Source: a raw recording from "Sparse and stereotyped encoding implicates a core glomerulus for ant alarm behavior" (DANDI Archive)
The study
The authors image odour-evoked calcium responses in the antennal lobe, the brain's first smell centre, of living clonal raider ants (Ooceraea biroi). They ask how alarm pheromones are represented across its glomeruli and how alike this is between individuals.

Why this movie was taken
It is one of many recordings, from the general odorant experiment; other recordings use alarm pheromones or paraffin oil (negative control). A 60-day-old transgenic worker expresses GCaMP6s in olfactory sensory neurons (ObirOrco-QF2, 15xQUAS-GCaMP6s; ie1-DsRed also inserted); their axons brighten as calcium rises. The right lobe was imaged by two-photon; up is lateral, right is anterior, though the picture may be rotated or mirrored. Ethylpyrazine (48%) was given from 2.3 to 7.3 s. There are 40 volumes, about 1.2 s apart, 0 to 47.18 s; 0.385 µm per pixel, each panel about 148 µm wide. Left: fluorescence, maximum projection of 8 of 33 planes (35-140 µm deep), dim planes brightened. Right: largest dF/F among these planes against the first two volumes, black 0% or less, white +513%; falls are not shown. Sideways movement was corrected, bleaching was not; movement or depth drift can cause speckle, patches or bright edges. Projection hides depth.

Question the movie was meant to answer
Does fluorescence in the lobe change around the ethylpyrazine stimulus, and if so where, when and for how long?

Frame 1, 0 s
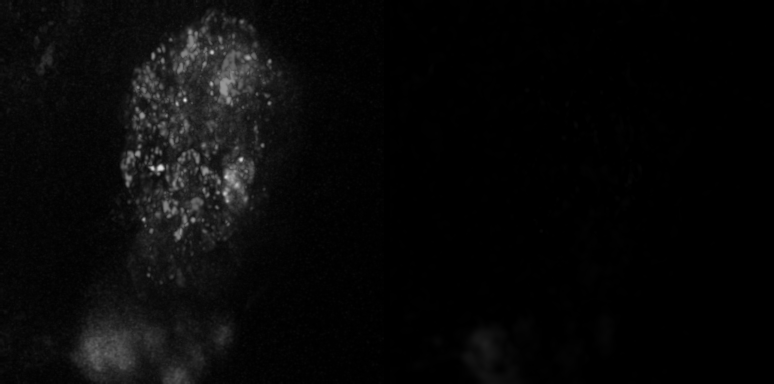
The antennal lobe is at rest, about two seconds before ethylpyrazine arrives. Olfactory sensory neurons in the antenna send their axons here. From other work, each neuron typically uses one odorant receptor together with the co-receptor Orco, and neurons sharing a receptor converge on the same glomerulus, so an odour is represented by which of the roughly 500 glomeruli become active. When odour opens the receptor channels, spikes travel to the axon terminals, calcium enters through voltage-gated channels, and GCaMP6s brightens. The signal therefore reports sensory input to the lobe, not the output of projection neurons.

Resting GCaMP6s already outlines the lobe as an oval packed with bright grains and short strands, probably axon terminals and bundles around and within glomeruli, with two fuller patches along one side that may be glomeruli with more indicator or higher resting calcium. Brightness alone cannot separate these. The diffuse glow medial to the lobe lacks this texture and its source is uncertain.

The dF/F map is almost empty over the lobe, as expected because this volume is half of its own baseline; the faint medial signal there precedes odour. The test is whether the pulse recruits a few glomeruli or many, and how long their calcium stays raised.

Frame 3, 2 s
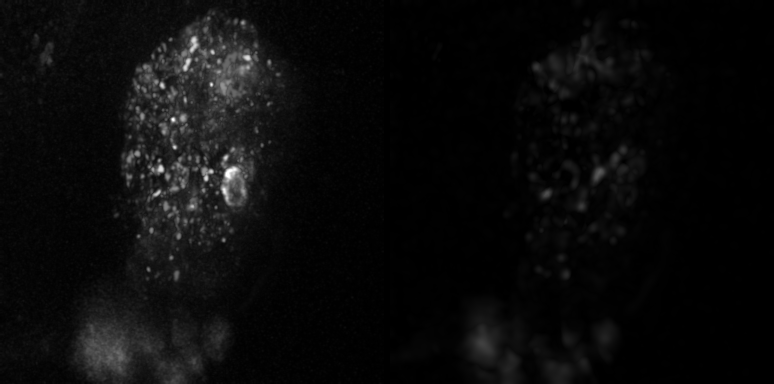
The lobe tissue shifts, probably in depth, just as ethylpyrazine is switched on, and this volume does not yet show an odour response. It was nearly unchanged at 1 s. Now grains across the whole lobe rearrange within one volume, dF/F rises as scattered speckle, and the textureless medial area rises too. The pulse began only about 0.1 s earlier, so sensory input is unlikely to be the cause. Another ethylpyrazine trial in this ant shows a similar jump at the same moment and an isopropanol trial a smaller one, so the ant probably moves, or is nudged by the air switching, whatever the odour.

The same shift can explain why the more medial of the two fuller patches sharpens into a bright ring about 10 by 16 µm, probably one glomerulus. In honeybees, sensory axons end mainly in the outer rind of each glomerulus, so a plane moved through such a rind would show a bright rim around a dimmer core. The ring is only weakly marked in dF/F, while the strongest spots lie beside it. A mid-lobe arc and several small spots also appear in dF/F with this jump. A true response should instead rise after it, while the surrounding grains stay still.

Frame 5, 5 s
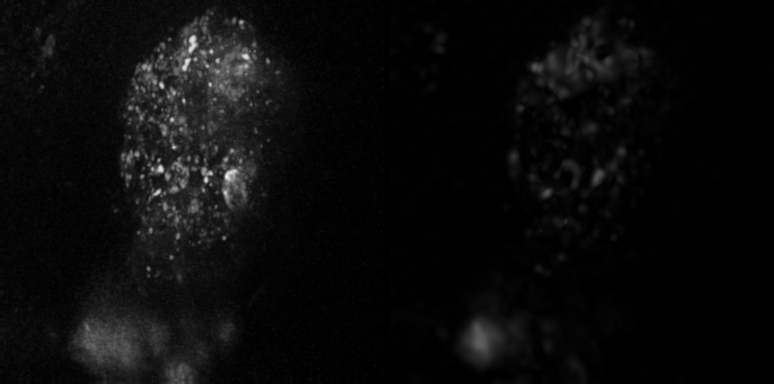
The lobe still shows no clear odour response midway through the pulse; most of its dF/F is what the 2 s shift left behind. The broad, streaked patch at the lateral end, about 45 µm across, rises from 2 to 4 s and then levels off by 5 s. Raw fluorescence barely brightens there, dark gaps run through it, and similar speckle covers the lateral end in another trial of this ant, so a tilt or settling in depth explains it at least as well as calcium accumulating in axon terminals.

The ringed glomerulus does not fill as a sustained response should: its anterior-medial rim dims and its dF/F fades, favouring a shifted plane, although a brief response is possible. Mid-lobe, an arc and a few spots hold the level they took at 2 s, as a lasting shift would give. The medial glow falls at 4 s and rebounds by 5 s under continuous odour, so it does not track the stimulus. The grains are now rearranging much less, which gives a steadier background against which later sensory calcium can be judged.

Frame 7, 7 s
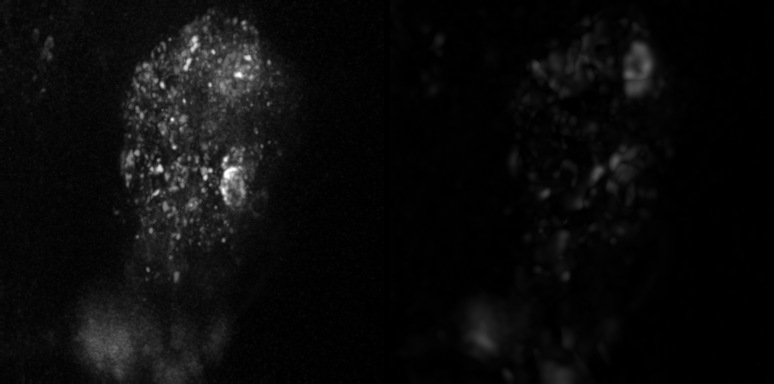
The lobe now gives its first glomerulus-like response, late in the pulse. At the anterior-lateral margin, beside the lateral fuller patch, mean dF/F roughly doubles at 6 s and again by 7 s, to about 90%, and fills a compact body about 12 by 20 µm, with a bright rim, a dimmer core and a smaller part beneath. This probably reflects calcium in the axon terminals of one or two glomeruli. Grains elsewhere keep their pattern while it rises, so the earlier shift does not account for it. Onset nearly 4 s into the pulse is slow for sensory neurons but ordinary for such recordings: a study of similar recordings treats the first five volumes as preceding detectable responses (PMC11265976). Other workers given ethylpyrazine begin responding between about 5 and 8 s. Odour delivery is the likely delay.

The ringed glomerulus brightens again in raw fluorescence, and dF/F begins to spread over its lateral side in several segments, possibly a second site. In another ethylpyrazine trial of this ant the same place also rises at 7 s. The broad lateral patch fades before odour ends, which further weakens it, although adaptation is possible. Most of the lobe stays dark, so any response is sparse.

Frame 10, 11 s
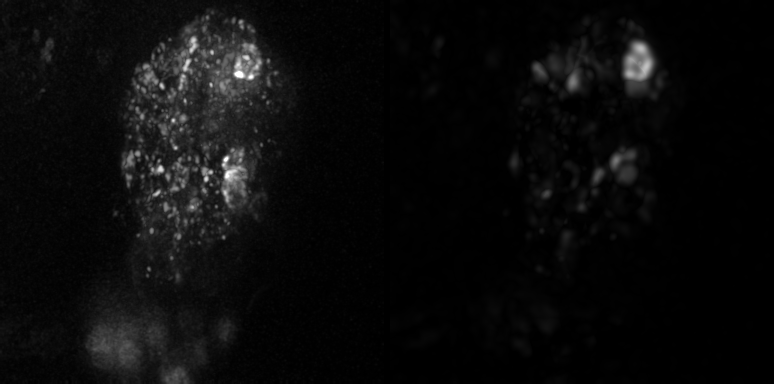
Sensory input to the anterior-lateral glomerulus now looks real and is still building after the odour. Its mean dF/F climbs from about 90% at 7 s to 150% by 8 s and nearly 200% by 11 s, almost 4 s after the pulse ends, with bright lobules filling the core. Raw GCaMP6s now outlines the same body as a knot of bright segments, probably clustered axon terminals. Grains elsewhere hold their pattern, so whole-lobe movement does not explain this rise well. A continuing rise suggests that the sensory neurons are still firing, perhaps because odour arrives late, lingers, or closes its receptors slowly.

A third, smaller site switches on now. At the lateral end, a spot only a few micrometres wide more than triples its dF/F between 7 and 11 s, from a level it had held since the early shift, and raw fluorescence there brightens as a short row of beads, probably terminals of another glomerulus. The other lateral spot grows much less.

Beside the ringed glomerulus, dF/F fills the lateral side at 8 s, then eases back into a few compact segments by 11 s. The mid-lobe arc barely changes, favouring a baseline offset. The medial glow peaks at 8 s and is nearly gone by 11 s, so it is independent of the glomeruli.

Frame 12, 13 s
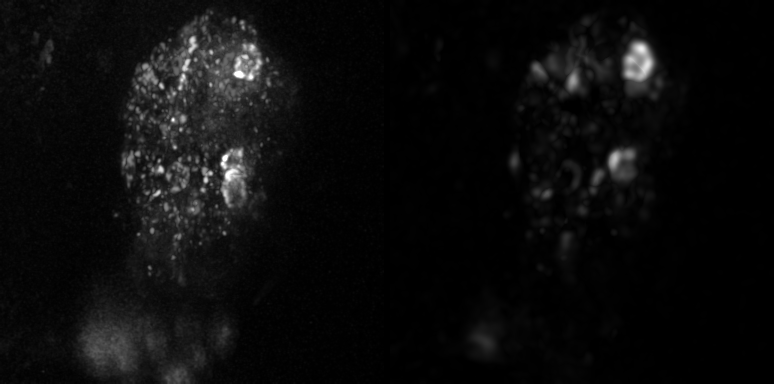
Several glomeruli are still gaining sensory calcium well after the pulse. The anterior-lateral glomerulus climbs a further fifth between 11 and 13 s, to about 240% mean dF/F, with the same lobules, although odour ended nearly 6 s earlier. GCaMP6s clearance alone would have lowered it, which favours continued firing of its sensory neurons, through late or lingering odour or slow receptor shutdown. The small anterior spot at the lateral end also keeps rising, by about a quarter, and its neighbour rises more weakly.

Just lateral to the ringed glomerulus, dF/F nearly doubles from its 11 s dip, and the segments join into a bright cap over a dimmer rounded core, about 11 by 13 µm. Raw GCaMP6s brightens there as a hooked loop beside the ring. My 11 s reading of several compact segments now looks less likely than one glomerulus with terminals concentrated in its rim. Its late rise could be slower input, but faint speckle, the mid-lobe arc and the small spots near it also strengthen slightly, so some depth drift may contribute.

The medial glow returns weakly without odour, confirming its independence.

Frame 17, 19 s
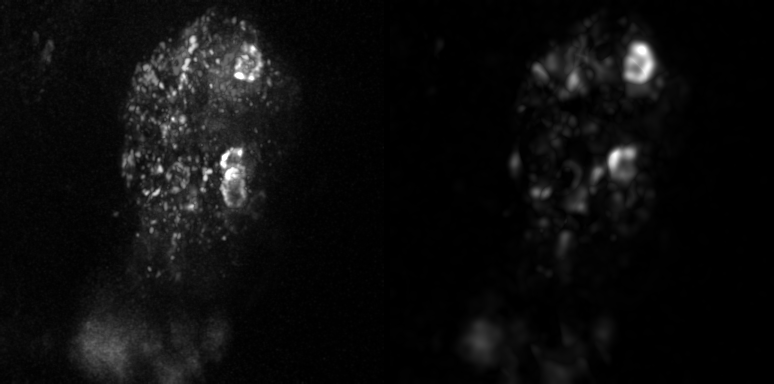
Neither main glomerulus has begun to recover nearly 12 s after ethylpyrazine ended, and the second is still strengthening. The anterior-lateral one gains only about a tenth more and keeps its lobed outline; its brightest lobe has reached the top of the display, so its peak is underestimated. The cap beside the ringed glomerulus fluctuates but rises by almost half to its highest value yet at 19 s, and its core brightens too. If this is calcium, the sensory terminals must still be receiving it, probably because lingering odour or slowly closing receptors keep the neurons firing; GCaMP6s clearance alone should be much faster. In Drosophila, strong odour pulses also prolong sensory firing beyond the stimulus (PMC4994068). The small lateral site levels off by about 15 s.

Drift still matters for the weaker features. The mid-lobe arc stays level, but the paired spots near it rise by half, so part of the cap's slow gain could be a changing plane. The anterior-lateral glomerulus is harder to explain this way, because it rose after the 2 s shift, while the texture around it held.

A faint patch medial to the arc appears by 15 s, nearly vanishes at 18 s and returns, which suggests small movements rather than recruitment. The medial glow is almost gone at 16-17 s and back at 19 s; such waxing and waning probably reflects tissue or fluid movement.

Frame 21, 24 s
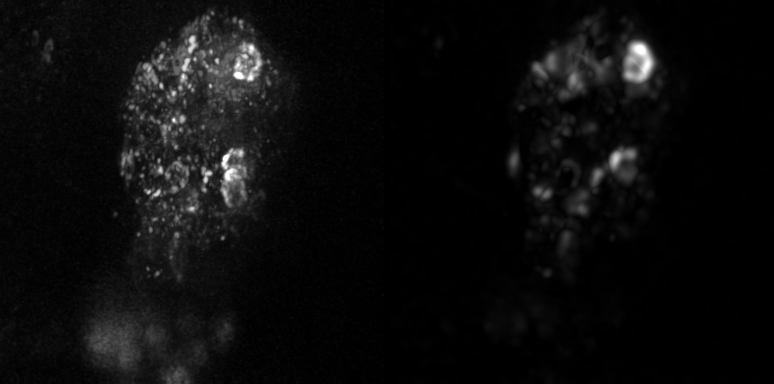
The two main responding glomeruli still hold a raised signal nearly 17 s after ethylpyrazine ended. The anterior-lateral one keeps strong dF/F, close to 270%, and the same lobed outline. The one beside the ringed glomerulus keeps its cap, whose dimming at 21 and 24 s recovers in between, so it is not yet clearly decaying. Calcium this persistent would need prolonged sensory firing or slow clearance from the terminals. The small lateral site stays raised and drifts down by only a few percent.

Drift does seem to be under way. The broad patch at the lateral end gradually refills with streaked dF/F by 24 s, long after odour, which further weakens it as an odour response. The ringed glomerulus loses some rim brightness in raw fluorescence, along with the core of its neighbour, so either calcium is starting to clear there or this part of the lobe is shifting. The round outline near the mid-lobe arc, probably another glomerulus's rim, is unchanged. The medial glow again vanishes and returns within seconds.

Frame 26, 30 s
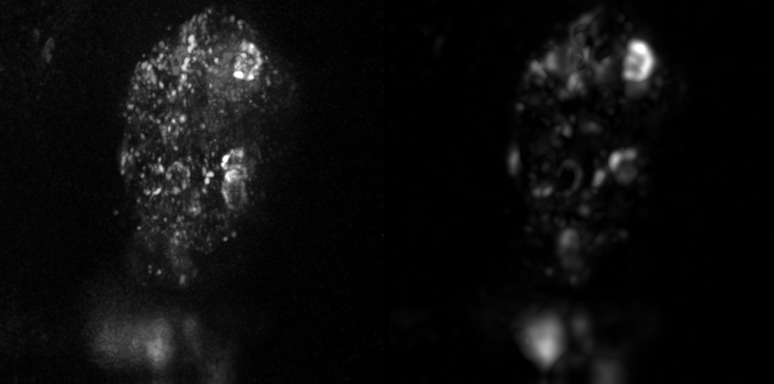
The anterior-lateral glomerulus still shows no decay nearly 23 s after ethylpyrazine ended, reaching its highest mean dF/F, about 280%, near 28 s, and its signal has now come through a visible tissue movement. At 30 s the medial glow surges within one volume and its raw outline reshapes, while the medial end of the lobe changes too: a strand there broadens, and the faint patch medial to the arc shrinks to a small spot. The ant probably moved, or fluid shifted beneath the brain. Yet this glomerulus keeps its lobes and loses only a few percent, so it does not depend on small momentary shifts. That favours retained calcium in its sensory terminals, although the movement seems strongest medially.

The glomerulus beside the ringed one is less steady. Its cap brightens at 25 s, falls back by 27 s and is slightly dimmer at 30 s, too irregular a change to call recovery. The streaked lateral patch stops gaining: it dips at 28-29 s and is back by 30 s, with no odour to explain either phase.

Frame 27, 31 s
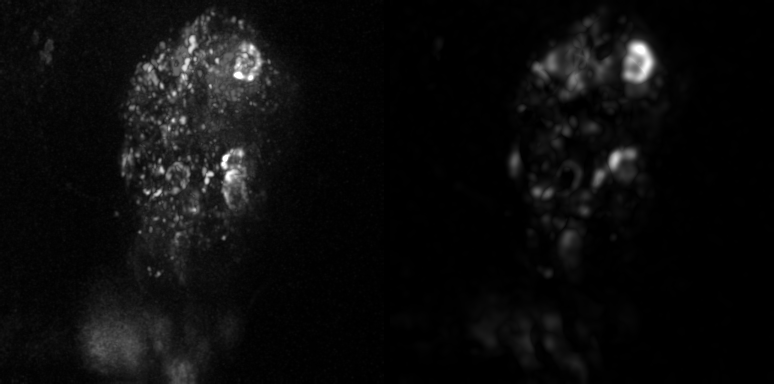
The tissue movement at 30 s proves brief, and the two responding glomeruli come out of it essentially unchanged. Within one volume the medial dF/F surge collapses to faint patches. In raw fluorescence the bright knot disappears, and the glow returns to the rounder shape and more posterior position it had just before. That rapid return fits tissue or fluid sliding back toward its baseline position better than calcium clearing from axons. The strand at the medial end of the lobe narrows and dims at the same time, so it probably moved with the glow.

The anterior-lateral glomerulus keeps its lobed outline and strong dF/F nearly 24 s after ethylpyrazine ended, and the cap beside the ringed glomerulus regains some brightness. The first shows no dependence on this displacement, which supports retained calcium in its sensory terminals; the second may have been slightly displaced by it. The mid-lobe arc is stable too, but it appeared with the 2 s shift, before either glomerulus rose, so its steadiness reports a baseline offset and says little about what keeps them bright.

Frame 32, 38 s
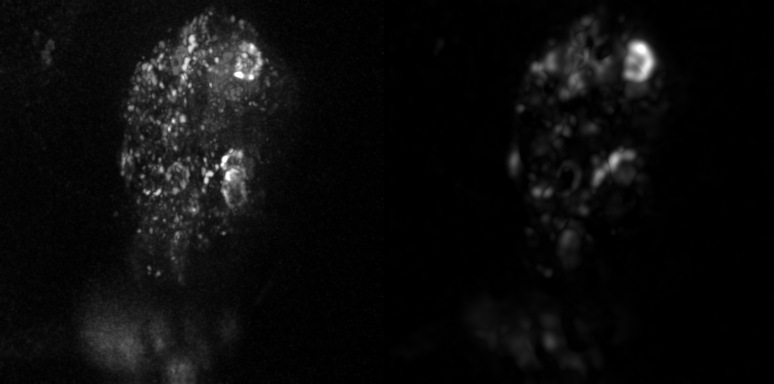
The anterior-lateral glomerulus still holds its calcium signal about 30 s after ethylpyrazine ended, while the glomerulus beside the ringed one seems to be losing its signal. In the anterior-lateral body, the lobes, dimmer core and strong dF/F hardly change, ending only slightly below their 28 s high. The other's cap is brightest at 33 s, then falls by about a third through 35 to 38 s, and its rounded core fades by a similar fraction. Compared with 19 s, core dF/F has roughly halved. That could be calcium clearing from terminals as firing wanes.

Over the same seconds, however, the neighbouring posterior-medial segment broadens and nearly joins the cap. Signal moving from one part to the next also fits a small tilt or depth shift, and earlier dips at this site reversed. The streaked lateral patch gains slightly and the arc and paired spots change little, so the loss is not shared across the lobe.

The medial glow's dF/F nearly disappears by 35 s and returns by 38 s, so tissue or fluid movement probably continues there.

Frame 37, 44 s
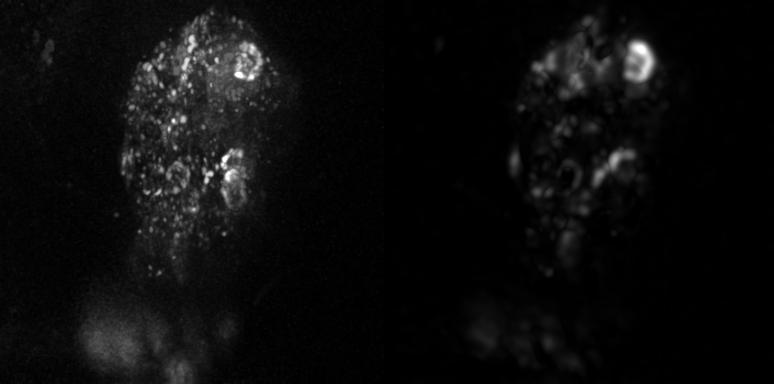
The glomerulus beside the ringed one fluctuates around a slow decline. Its cap brightens again by 41 s, then eases back by 44 s to about its 38 s level, with the posterior-medial segment still attached. The core, however, is dimmer than before, at less than half its 19 s dF/F, and the ringed glomerulus has returned to about its raw brightness of 4-5 s, before either rose. Calcium may therefore be clearing slowly from these terminals beneath the fluctuations. The paired mid-lobe spots fade as well, so depth drift probably contributes.

The quick changes look mechanical. The cap's rebound comes as the medial glow's dF/F falls to almost nothing at 40-41 s, and the cap eases as the glow returns. A patch between the mid-lobe arc and the medial strand also brightens briefly at 39-40 s. These linked, reversible changes without odour suggest small tissue movements rather than renewed sensory input.

The anterior-lateral glomerulus stays strong and lobed almost 37 s after ethylpyrazine ended, with mean dF/F only about a tenth below its 28 s high. Its sensory terminals may still be firing or clearing calcium slowly.

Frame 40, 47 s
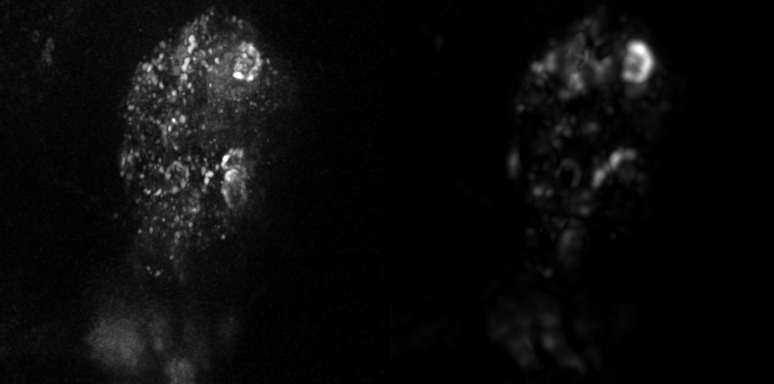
The recording ends with the anterior-lateral glomerulus still strong and lobed almost 40 s after ethylpyrazine ended, having lost only about a sixth of its highest mean dF/F. The glomerulus beside the ringed one has recovered partly: by 47 s its cap has less than half its 19 s dF/F and its core about a third. Quiet parts of the lobe dim by only a few percent, so bleaching explains little of this; slow calcium clearance fits, but the paired mid-lobe spots also fade, so drift shares in it.

The tissue movement suspected at 39-41 s repeats. At 45 s the medial glow's dF/F almost vanishes while the patch between the mid-lobe arc and the medial strand brightens. By 46 s the glow is back and the patch has faded. This opposite pairing, without odour, fits small reversible shifts better than sensory firing.

Overall, the response is sparse: the anterior-lateral glomerulus rises late in the pulse and stays raised, with two weaker sites, the cap and a small lateral spot. All three rose after the 2 s shift, so that shift alone cannot explain them. Two other workers given ethylpyrazine show comparable compact anterior-side sites that rise at 5-8 s and stay raised. In another ethylpyrazine trial of this ant, however, only the cap rises, more weakly, so the anterior-lateral response is not certain to repeat.

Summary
Olfactory sensory neurons carry odour signals from the antenna to the antennal lobe. From other work, neurons sharing a receptor converge on one glomerulus, and spikes let calcium into their terminals, where GCaMP6s brightens. Before ethylpyrazine, the lobe showed granular resting signal and almost no dF/F. At about 2 s, too soon for odour, the whole texture shifted, probably in depth; one glomerulus sharpened into a ring, and speckle, a mid-lobe arc and a streaked lateral patch appeared in dF/F. At 6–7 s, against a steadier texture, an anterior-lateral glomerulus began to brighten. Its mean dF/F kept climbing after the pulse, from about 90% at 7 s to 200% at 11 s and 260% at 19 s, was highest near 28 s, and lost only about a sixth by 47 s. Beside the ringed glomerulus, scattered segments became a rim-like cap, which peaked at 19 s and fell, with fluctuations, to about half, while its core fell to about a third. A small lateral spot rose from 8 to about 15 s. Most of the lobe showed little increase. The medial glow rose and fell without following the odour, and a clear tissue movement came at 30 s.

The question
Yes, fluorescence changes around ethylpyrazine, at a few sites. The best-supported is the anterior-lateral glomerulus: almost dark in dF/F at 0 s, clear at 7 s, and still strong at 47 s, so its rise lasts at least 40 s and its end was not recorded. The cap beside the ringed glomerulus begins at 7 s, is strongest near 19 s, and recovers partly by 47 s. The lateral spot is a smaller, later candidate. The late onset is not evidence against odour: a study of similar recordings uses the first five volumes as pre-response baseline (PMC11265976), and in two other workers ethylpyrazine sites rise at about 5 and 8 s and stay raised. All three rises follow the 2 s shift, so that shift cannot explain them, although later drift affects the weaker sites. One trial cannot prove that odour caused them: in another ethylpyrazine trial of this ant the shift recurs and the cap rises more weakly, but the anterior-lateral glomerulus does not. Neither site rises comparably to isopropanol in this ant.

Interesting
1. The anterior-lateral signal outlasts the pulse by about 40 s and keeps rising for several seconds after it. Sensory neurons may keep firing because strong odour lingers or receptors close slowly, or calcium may clear slowly. In Drosophila, strong odour pulses prolong sensory firing, and at the highest strength activity in the terminals too (PMC4994068), though shown over seconds. Confidence that the signal persists is high; that it is calcium, fairly high. Measuring odour at the antenna, recording from the antenna, varying the dose and adding a calcium-independent label for depth would separate these.

2. The anterior-lateral glomerulus responds in this trial but not in another with the same odour in the same ant. Adaptation, an already raised resting signal (raw fluorescence there is brighter in the other trial) or a changed plane could explain this; the trial order is unknown. Confidence in the difference is high; in its cause, low. Ordered repeats with long rests and paraffin oil controls would test it.

3. Both main sites show bright rims or lobes around dimmer cores, and a ring also lights up in another worker. Sensory terminals may occupy an outer rind or separate compartments, as in some other insects. Confidence is moderate, because projection and a shifted plane can also expose rims. Single-plane stacks with membrane and synaptic labels would test it.

4. The lobe jumps as the stimulus begins, and the medial glow later moves and fluctuates. The ant may react to the air switching, or body movement and fluid flow may displace tissue. Confidence in movement is high; in its source, low. Filming the ant during faster imaging, with paraffin oil trials, would show what triggers it.

